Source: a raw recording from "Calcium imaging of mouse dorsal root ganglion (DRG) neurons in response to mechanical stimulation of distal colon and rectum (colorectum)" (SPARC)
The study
The authors image dorsal root ganglia (T12 to S1) still connected to the colorectum ex vivo, in warm Krebs solution, applying mechanical and then chemical stimuli to the colorectum to characterise its sensory neurons and map where they lie in the ganglia.

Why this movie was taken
It is one of many recordings, of several ganglia, mice and stimuli, and was not chosen for what it shows. It films the L6 ganglion of a male mouse, 18 weeks, zymosan group (not explained in the record). VGLUT2 sensory neurons express GCaMP6f (brighter when calcium rises); widefield. The stimulus, read from the file name, is probably graded distension (15 to 60 mmHg); onset times are not recorded. "Lyr2" may mean a second focal layer, which is unconfirmed. Top: fluorescence as deposited, reduced in size. Bottom: the same field aligned, each spot's rise over its baseline relative to its surroundings (black none, white 4%), lightly smoothed; whole-field changes are hidden, and movement, focus shifts, debris or dust can light it up. 175 frames, 0 to about 35 s (estimated timing), one in 12 kept, so brief events can be missed. Scale unknown.

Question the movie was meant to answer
Do any neurons in this ganglion change their calcium signal during the recording, and if so, where and when?

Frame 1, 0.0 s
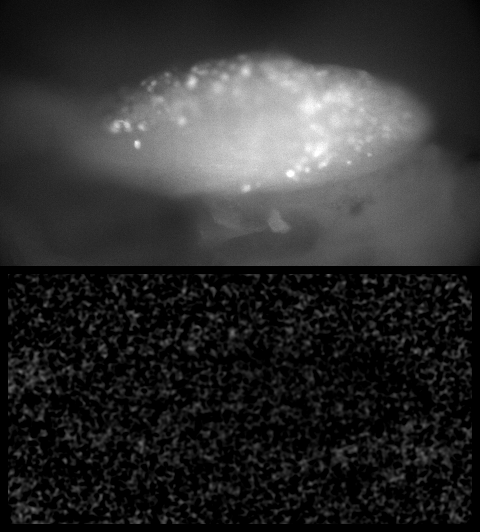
The L6 dorsal root ganglion holds the cell bodies of sensory neurons, each of which sends one axon branch to the periphery and another toward the spinal cord. The ones of interest here end in the colorectum. Stretching the gut wall opens mechanically gated channels in those endings. The resulting spikes travel to the ganglion, where calcium enters the soma through voltage-gated channels and GCaMP6f brightens. Sustained firing sums into a signal that decays over roughly a second or more. VGLUT2 marks most glutamatergic afferents, serving skin and muscle as well as viscera, so only a small minority of these somata probably supply the colorectum. Graded distension should recruit them by threshold, low-threshold afferents first and high-threshold ones at noxious pressures.

For now the neurons appear to be at rest. Labelled somata crowd the margins and one half of the spindle-shaped ganglion, while the smooth glow between them is probably axon bundles and out-of-focus cells. The brightest somata need not be active, since reporter level, resting calcium and depth also set brightness. The rise map shows only fine grain and faint diffuse patches, some outside the ganglion, with no soma-sized signal, so no neuron is detectably responding yet.

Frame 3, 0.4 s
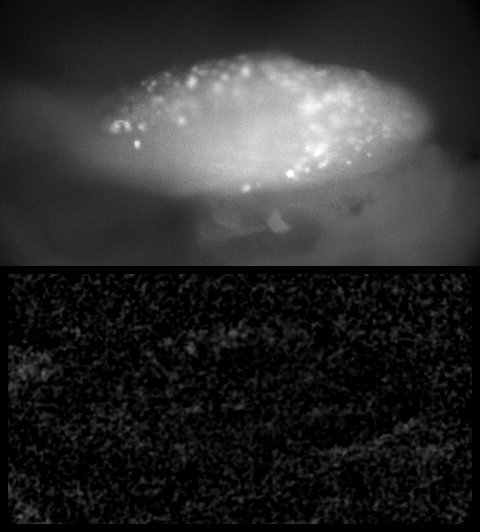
The ganglion's neurons still appear to be at rest, with no soma showing a clear calcium rise over these 0.4 s. A burst of spikes reaching a soma should brighten GCaMP6f within a few tenths of a second and leave a compact signal that outlasts the firing, and none appears.

Two faint, roughly soma-sized spots lie over the labelled neurons along the upper margin, and they were already hinted at in the first frame. They stand out a little better now mainly because the surrounding grain has faded, and they do not grow. They could reflect slightly raised calcium in those cells, but equally faint patches lie over the blurred tissue beyond one end of the ganglion and along its lower border with neighbouring tissue, where few labelled somata are evident. The tissue does not measurably move over this time, so these patches are probably a standing difference in focus or brightness from the rest of the recording rather than movement. So far nothing indicates that distension has begun to recruit afferents here.

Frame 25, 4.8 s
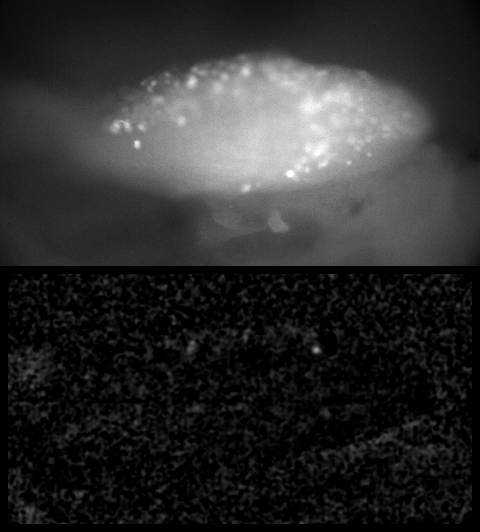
One neuron now appears to have become active, the first convincing calcium rise in this ganglion. It lies in the soma-rich half, just inside the upper margin beside the brightest cluster. It switched on abruptly, silent at 2.0 s and close to its full level by about 2.4 s, and has stayed on a nearly flat plateau, about 4% above its surroundings, through 4.8 s. A plateau lasting more than 2 s after so quick an onset suggests steady repeated spiking, with calcium entry balanced by removal, rather than a single spike or a brief burst.

Movement is unlikely, since equally bright neighbours do not light up with it and the tissue is almost perfectly still. The faint spots farther along the upper margin and the lower-border signal merely persist, as standing differences would.

One responder could be a low-threshold colorectal afferent. Nothing else in the ganglion or the surrounding tissue changes when it switches on, however, so spontaneous firing is probably the better reading for now.

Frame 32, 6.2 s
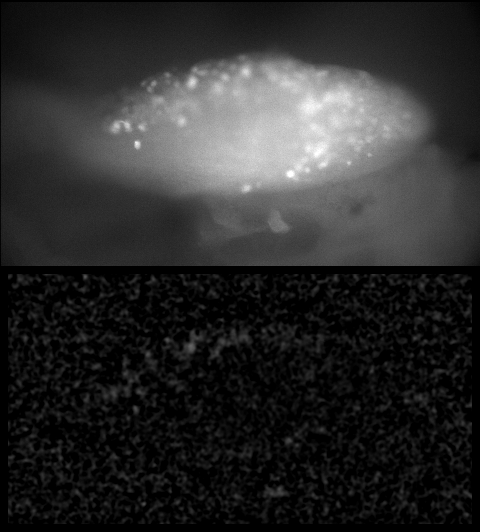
The active neuron has probably stopped firing and is clearing its calcium. Its plateau breaks at about 5.0 s and falls to half by about 5.2 s, with a weak remnant at 6.2 s, so it was raised for about 3 s. Once spikes stop, voltage-gated channels close, pumps and exchangers probably remove the calcium, and GCaMP6f dims as calcium unbinds. A flat plateau followed by this fall fits steady firing that ended, not a brief burst.

At 6.0 to 6.2 s the whole field dims in one step, by about 2 to 3% overall and 5 to 6% in the tissue outside the ganglion, while the image shifts by only a fraction of a soma. The lower-border streak fades with it. Other distension recordings of this same ganglion dim in repeated periods of about 5 s, and its mucosal-flow recordings in one long period. The same type of preparation was distended in 5 s steps at 15, 30, 45 and 60 mmHg through computer-controlled valves [PMC6513768]. So this dimming probably marks the start of the first distension step, though what dims the light is unknown. The neuron began and ended before it, so that step did not cause its firing. No other neuron has convincingly responded yet.

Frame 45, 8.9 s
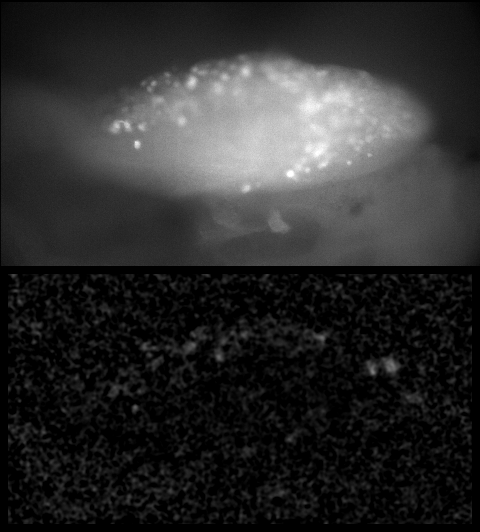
Two neighbouring neurons near the end of the soma-rich half now appear to have become active, probably in response to the first distension step. Both were quiet until the field dimmed at 6.0 to 6.2 s. One was raised by 6.4 s, peaked around 7.6 s at about 3% and was fading by 8.9 s, while its neighbour climbed more slowly and has now drawn level or slightly ahead. These separate time courses argue for two cells with different firing patterns, and against tissue movement or the step in brightness, which should affect both at once. The first probably adapts, while the second is still taking in calcium about as fast as it clears it.

A third signal on the upper margin beside the brightest cluster rose with them, peaked near 7.0 s and remains at much of that strength. It lies nearly two soma widths from the first responder, whose own site keeps dimming, so it is a different cell.

Three onsets within about half a second of the inferred step favour a shared input from the gut wall. Coupling between neurons, which increases in ganglia of mice with an inflamed colon [PMC4602093], is possible but untested here. The opposite end's marginal somata brighten faintly as a group, more as a shift in focus would do.

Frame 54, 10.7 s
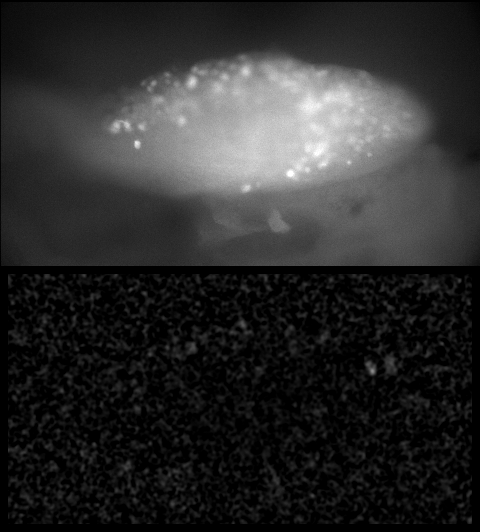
The two neighbouring neurons near the end of the soma-rich half have swapped rank while the inferred first distension step continues. The slower-rising one stayed strong until about 10 s, then lost about half its signal by 10.5 s, so it has probably reduced its firing and is clearing calcium. The faster-rising cell, already dimming at 8.9 s, did not keep falling: it brightened modestly from about 9.7 s and is now the stronger. My suggestion that it had simply adapted now looks too simple; a second burst or continued firing on a lower level fits better. Opposite trends in adjacent cells again argue for separate spike trains rather than movement, and against tight coupling. They could share the stretch as a drive and still differ in how fast their endings adapt.

The third cell, beside the brightest cluster, has fallen to about half its peak but is still faintly raised. The faint arc of marginal somata also subsides, and no new neuron convincingly joins.

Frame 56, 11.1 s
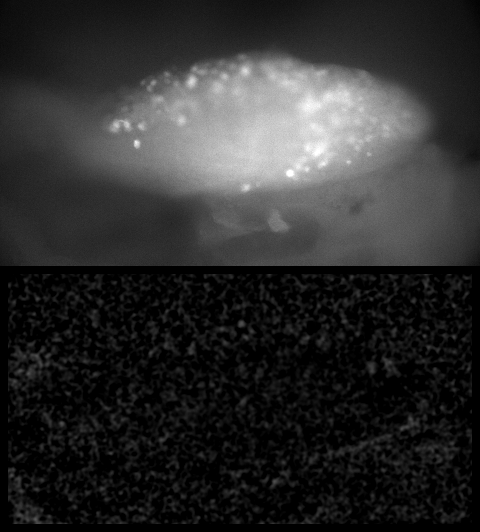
The last two active neurons are now probably returning to rest as the first distension step ends. At 10.9 s the whole field brightens again in one step, back to its level before 6 s, which gives a dim period of about 4.7 s, close to the 5 s steps used in this type of preparation [PMC6513768]. The faster-rising cell, the stronger at 10.7 s, weakens at once and by 11.1 s is about as faint as its neighbour. Release of gut-wall stretch would close the mechanically gated channels in the endings, so spiking would stop and calcium would be extruded with nothing to replace it.

The thin streak along the ganglion's lower border and the diffuse patches beyond the opposite end return with the brightening. They mark tissue outside the ganglion, which brightens about twice as much as the ganglion does, so they are not calcium. The image shifts only slightly at the same time, but a small focus change may exaggerate the fall, so the cells' clearance rate should not be read from these 0.4 s. No new neuron convincingly joins.

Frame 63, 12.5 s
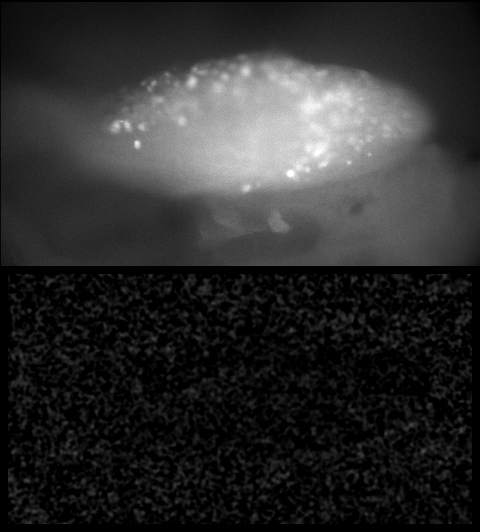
The two neighbouring neurons near the end of the soma-rich half are returning to rest after the inferred first distension step. Both are weak at 11.3 s and close to the grain by about 11.7 to 12.1 s, consistent with spiking having stopped and calcium being cleared.

A different cell fired briefly as they faded. A compact, soma-sized signal on the lower margin, near the brightest marginal soma, appears by 11.3 s, peaks at 11.5 to 11.7 s at 2 to 3% and has fallen most of the way by 12.3 s. This rise within about 0.4 s and slower fall over about a second fits a short burst, probably a few spikes. It stays in place while its neighbours remain dark, and the field's brightness and position are steady at that moment, which argues against movement. It comes while the gut is probably not distended, so it could be spontaneous or a response to the release of stretch.

At 12.5 s the field begins to dim again, and the lower-border streak and the diffuse patch beyond the opposite end fade with it, probably the start of a second step. No neuron is detectably active now.

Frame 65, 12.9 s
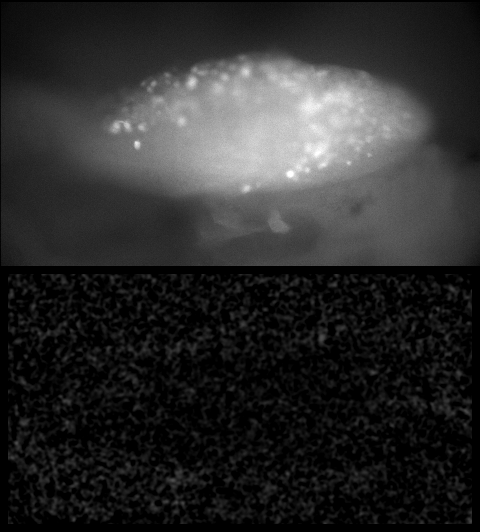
The ganglion's neurons are still almost at rest as the second distension step probably begins. The field finishes dimming by 12.7 s, and the lower-border streak and the patch beyond the opposite end disappear with it. If this marks the stimulus, only 0.2 to 0.4 s of stretch has passed, which is about the delay before the first clear rise in the previous step.

The one hint is a faint, compact spot at the upper margin of the soma-rich half, barely above the grain at 12.9 s. It lies where the third cell of the previous step was active, and well over a soma width from the first responder. It could be the start of another calcium rise in that third cell, but a single weak appearance does not separate it from noise. The two neighbours near the end of the soma-rich half are no more than marginal, and the lower-margin cell stays dark.

The preceding quiet shows that the earlier activity was not sustained between steps.

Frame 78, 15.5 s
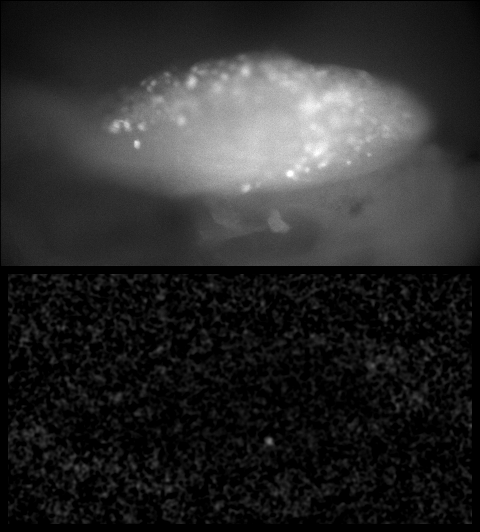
Neurons that fired in the first distension step are probably firing again, more weakly, in the second. The hint at the upper margin proved to be a weak rise: it is clearest from 13.3 to 14.1 s and fades after that. It lies at the position of the third cell of the first step, not at that of the first responder. Near the end of the soma-rich half, the faster-rising cell of the pair rises by 13.3 s, peaks about 13.5 s at roughly half its earlier strength and is fading by 14.1 s. Two onsets within about half a second of the field's dimming, at sites that did the same before, favour a response to stretch. The smaller peaks could reflect adaptation or desensitisation.

As these subside, the lower-margin neuron switches on: absent at 14.7 s, rising by 15.1 s, strongest near 15.3 s and still bright at 15.5 s. It occupies exactly the place of the 11.5 s signal, so it is almost certainly the same cell. It fires well after the step began and fired earlier between steps, so its bursts are probably spontaneous. The haze near the pair is probably weak, blurred activity of those two cells.

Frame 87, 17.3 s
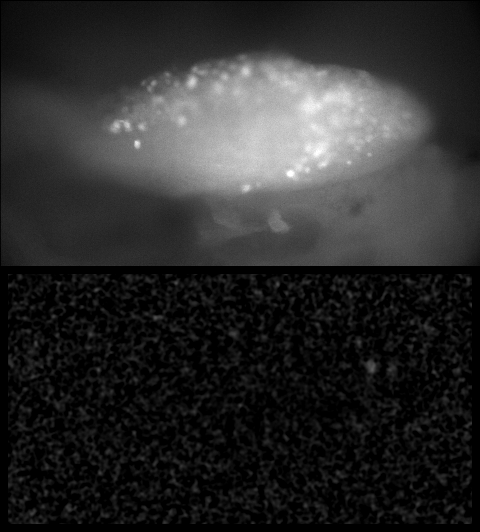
The faster-rising cell of the pair near the end of the soma-rich half is probably firing in repeated weak bursts during the second distension step, while the lower-margin neuron goes quiet. The lower-margin cell is at about half its peak by 16.1 s and near the grain by 16.5 s, so its calcium was cleared over about a second, as expected after only a few spikes.

The other cell emerges from what I called haze at 15.5 s. Its signal is clearer at 16.1 s, drops by 16.5 s, then recovers from 16.9 s to 17.3 s. This fits a second calcium influx before full clearance, though the swings are small. A fainter neighbour is visible at 17.3 s. The two lie at the positions of the pair active around 8.9 s, so they are most likely the same cells, responding less than in the first step.

The opposite end shows only grain, so activity remains confined to a few cells. At 17.3 s the field starts to brighten, about 4.7 s after it dimmed, as if this step too were ending. Waxing and waning within a step could come from gut-wall tension that fluctuates or from the endings' own irregular firing.

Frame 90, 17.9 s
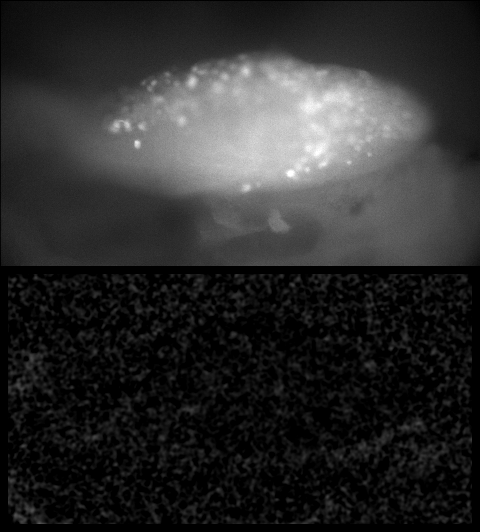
The pair near the end of the soma-rich half is probably returning to rest as the second distension step ends. The field steps back to its brighter level at 17.3 to 17.5 s. Both cells are still raised at 17.5 s. The fainter neighbour is lost in the grain by 17.7 s, while the stronger cell dims and is barely visible at 17.9 s. A fall over about 0.4 s fits a small calcium load being cleared once stretch is released and spiking stops.

The lower-border streak and the haze beyond the opposite end return with the brightening, as they did at 10.9 s. They are tissue outside the ganglion brightening more than the ganglion itself, not firing somata. That the pair has now faded twice just after this change supports reading it as the end of a step, with the cells following the stimulus. A slight focus change might still exaggerate the decline, so it does not securely measure clearance. No new neuron convincingly responds.

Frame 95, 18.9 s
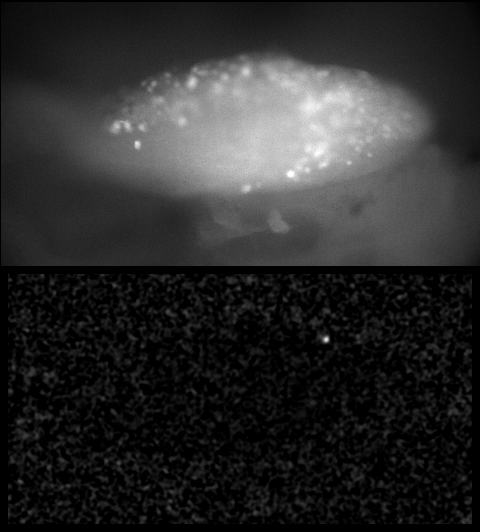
One neuron at the upper margin of the soma-rich half is now firing, probably in a sustained train. Its compact calcium signal begins weakly by about 18.1 s, is clear by 18.5 s and climbs steeply between 18.5 and 18.9 s, to about 8% above its surroundings. A single spike should bring GCaMP6f close to its peak much sooner, so a climb over about 0.8 s fits repeated spikes, each adding calcium faster than pumps and exchangers remove it. The cell lies nearly two soma widths from the first responder, so it is a different one. It sits within about a soma width of the third cell of the first two steps, and may be that cell or its immediate neighbour.

The field dims again between 18.7 and 18.9 s, probably the start of the third distension step, and the lower-border streak vanishes with it. The neuron's first weak rise came before that, while the gut was probably not distended, and its steepest part coincides with it. Ongoing firing boosted by stretch would fit, but so would a spontaneous burst that happened to come then. Neighbouring somata stay dark, so the brightness step alone does not explain it. The earlier pair remains quiet.

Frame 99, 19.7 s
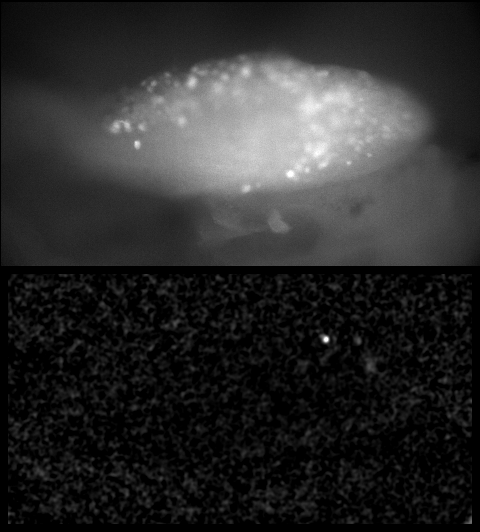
The neuron at the upper margin of the soma-rich half is still firing strongly in what is probably the third distension step. Its signal levels off at about 10% above its surroundings from 19.3 s through 19.7 s, the largest rise of the recording so far and beyond the map's 4% ceiling. More than half a second of level signal supports my reading of a sustained spike train: influx keeps pace with removal, unlike the brief bursts at the lower margin.

Other neurons may be joining. A faint, roughly soma-sized spot farther toward the end of that half hovers just above the grain from 19.1 s and is clearer by 19.7 s. A more diffuse patch deeper among the somata is hinted at by 19.3 s and plain from 19.5 s. It overlaps the place of the faster-rising cell of the pair, so that cell is probably responding a third time, more weakly than in the first two steps.

One afferent that becomes prominent now, while another responds less each time, suggests that the two are not simply following the same pressure. If the steps rise in pressure, the strong cell could have a high threshold, but its early start argues for caution.

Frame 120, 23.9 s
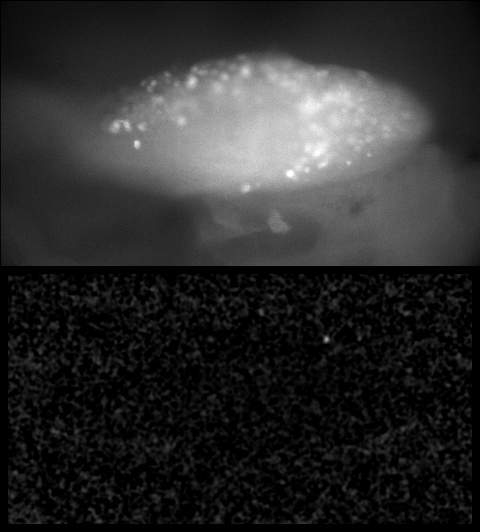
The neuron at the upper margin of the soma-rich half is probably firing in a slowing, irregular train through the third distension step. Its calcium signal drops by 20.5 s, recovers near 21.1 to 21.7 s, then is weaker at 22.5 and 23.3 s. It is moderately brighter again at 23.9 s but well below its 19.7 s level. Each recovery at the same soma implies fresh calcium influx after partial clearance, and the lower average suggests adaptation to a held stretch, or a weakening drive.

The possible recruits are weaker. The small spot toward the end of that half dips by 20.5 s, returns at about 21.3 to 21.7 s and is lost by 23.7 s. The patch at the faster-rising cell of the pair also returns near 21 s, then sinks into the grain by 23.3 s. Their partial parallel with the strong cell could mean a shared drive, such as small changes in gut-wall tension.

The field steps back to its brighter level at 23.9 s, about 5 s after it dimmed, so this step has probably just ended.

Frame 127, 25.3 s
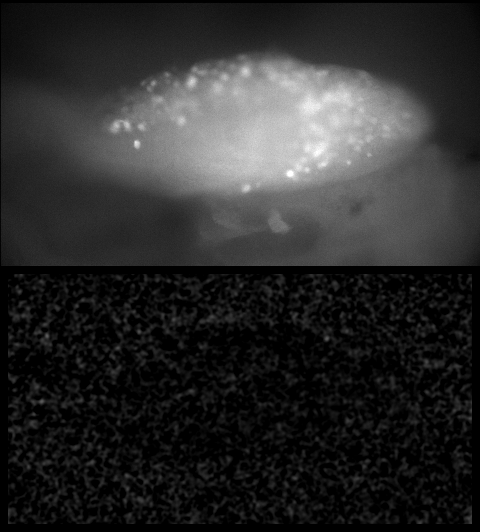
The neuron at the upper margin of the soma-rich half has probably stopped firing between distension steps and is clearing calcium. Its compact signal holds at 24.1 s, weakens through 24.3 and 24.5 s and is lost by about 24.9 s, within a second of the field's brightening at 23.9 s. No other neuron convincingly responds.

At 25.3 s the field dims again, and the lower-border streak and the haze beyond the opposite end, present since 23.9 s, disappear with it. This is probably the start of a fourth step. A faint spot returns at the neuron's position at the same time, too weak on its own to call renewed firing.

The three returns to the brighter level so far, at 10.9, 17.4 and 23.9 s, are 6.5 s apart, and each dim period lasts close to 5 s. Such regularity suits a controlled stimulus better than gut contractions or perfusion. This cell faded after its step ended, as the pair did after theirs, which fits release of stretch, although it had already begun to weaken before.

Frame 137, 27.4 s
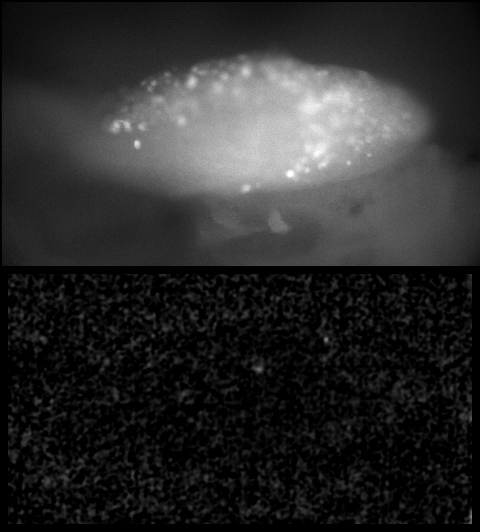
The neuron at the upper margin of the soma-rich half is probably firing again in the fourth distension step, so the faint spot at 25.3 s was likely the start of another burst. Its compact calcium signal is clear at 25.7 s, strongest near 25.9 to 26.1 s and weaker from 26.4 s, yet still detectable at 27.4 s. It began within about 0.4 s of the field's dimming, after going dark in the gap between steps, which strengthens the case that stretch drives it. A quick rise and a slow, incomplete fall over about 1.5 s fits an initial burst that adapts. The peak stays well below that at 19.7 s, so if pressure is higher in this step, the cell must be adapted or fatigued.

A second neuron joins in the middle of the ganglion, where few somata are distinct. Its patch is faint by 26.6 s, clear at 27.0 s and holds at 27.4 s. It is compact and about the size of other active somata, and the field is steady, so a deeper cell is likelier than a focus change. It starts more than a second into the step, so stretch need not be its cause.

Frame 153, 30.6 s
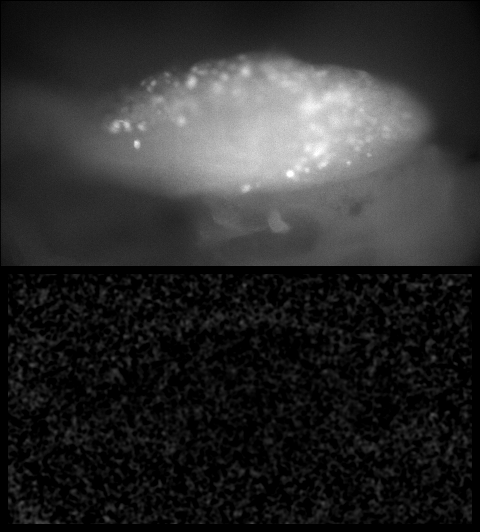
The lower-margin neuron fired another brief burst late in the fourth distension step, and by 30.6 s little activity remains. Its compact signal is absent at 29.0 s, bright from 29.4 to 29.8 s, fading by 30.2 s and nearly gone by 30.6 s, as expected when a few spikes' worth of calcium is cleared within about a second. It occupies the same place as the 11.5 and 15.5 s signals, so this is the third burst of one cell. The three fall between steps, in mid-step and late in a step, so they do not follow the stimulus and are probably spontaneous.

The two earlier signals end first. The upper-margin neuron is barely detectable by 28.0 s, while the mid-ganglion patch holds until then and fades from 28.2 s, so its transient lasted between one and two seconds.

From about 28 to 30 s a small spot on the lower margin toward the soma-rich tip, with haze around the tip itself, brightens and then fades before 30.6 s. The field is steady meanwhile, so weak firing of one or more out-of-focus cells is possible, though unproven. The field brightens again between 30.4 and 30.6 s, probably the end of the fourth step.

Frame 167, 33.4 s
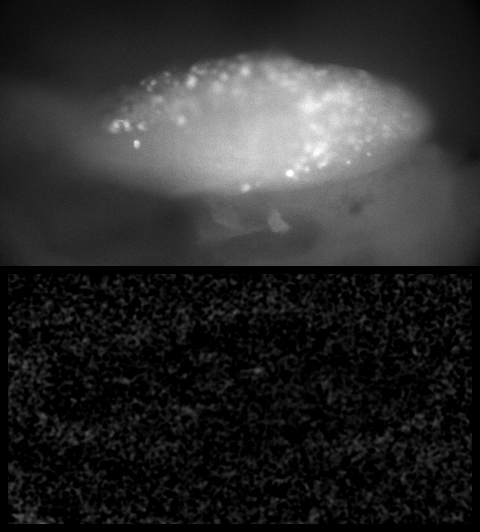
The ganglion's neurons have probably stayed close to rest for almost 3 s since the fourth distension step ended. Neither the upper-margin cell, the pair nor the lower-margin burster shows renewed calcium influx, so any firing there is too sparse to detect. The one hint is a faint spot in the middle of the ganglion, suggested from about 31.8 s, weaker at 33.0 s and clearer at 33.4 s. It lies at the place of the 27 s signal, so the same deep cell may be firing weakly, but it only modestly exceeds the grain.

The field has stayed at its brighter level since 30.6 s, and the lower-border streak and the haze beyond the opposite end persist with it, as they did before 6 s and between the dim periods. No further dimming has come, already longer than any gap between steps, so the series of four probably ended at 30.5 s. Four steps match the protocol described for this type of preparation [PMC6513768]. Quiet in the cells that fired during the steps fits the loss of gut-wall drive.

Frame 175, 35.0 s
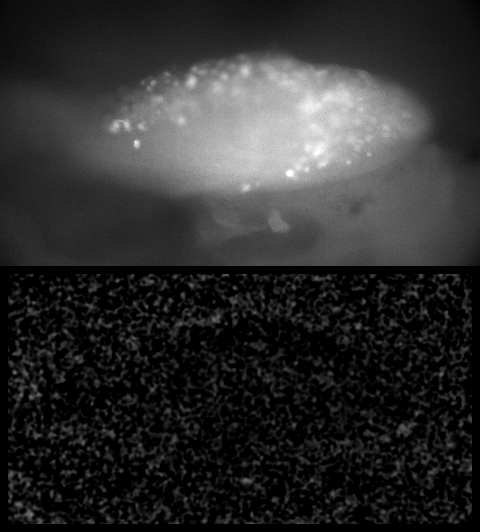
The ganglion's neurons end the recording close to rest, with no soma showing a convincing new calcium rise. The faint mid-ganglion spot is strongest near 33.8 s and lingers until 34.8 s, so weak ongoing firing in a deep cell is possible but unproven. The lower-border signal and a faint band along the upper edge toward the opposite end follow tissue borders and belong to the brighter state of the field, not to neurons. The grain is stronger throughout the field at 35.0 s, which makes its isolated specks poor evidence of activity.

Overall, a few neurons did change their calcium, in the soma-rich half, at the lower margin and in mid-ganglion, between about 2 and 30 s. Four dim periods, from about 6.1, 12.6, 18.9 and 25.3 s and each close to 5 s long, probably mark the distension steps. The pair near the end of the soma-rich half rose in the first two, and the strong upper-margin cell was most active in the last two. The first responder fired before any step, and the lower-margin cell without regard to them. Recruitment did not grow progressively, and without recorded stimulus times and pressures the response classes remain unassigned.

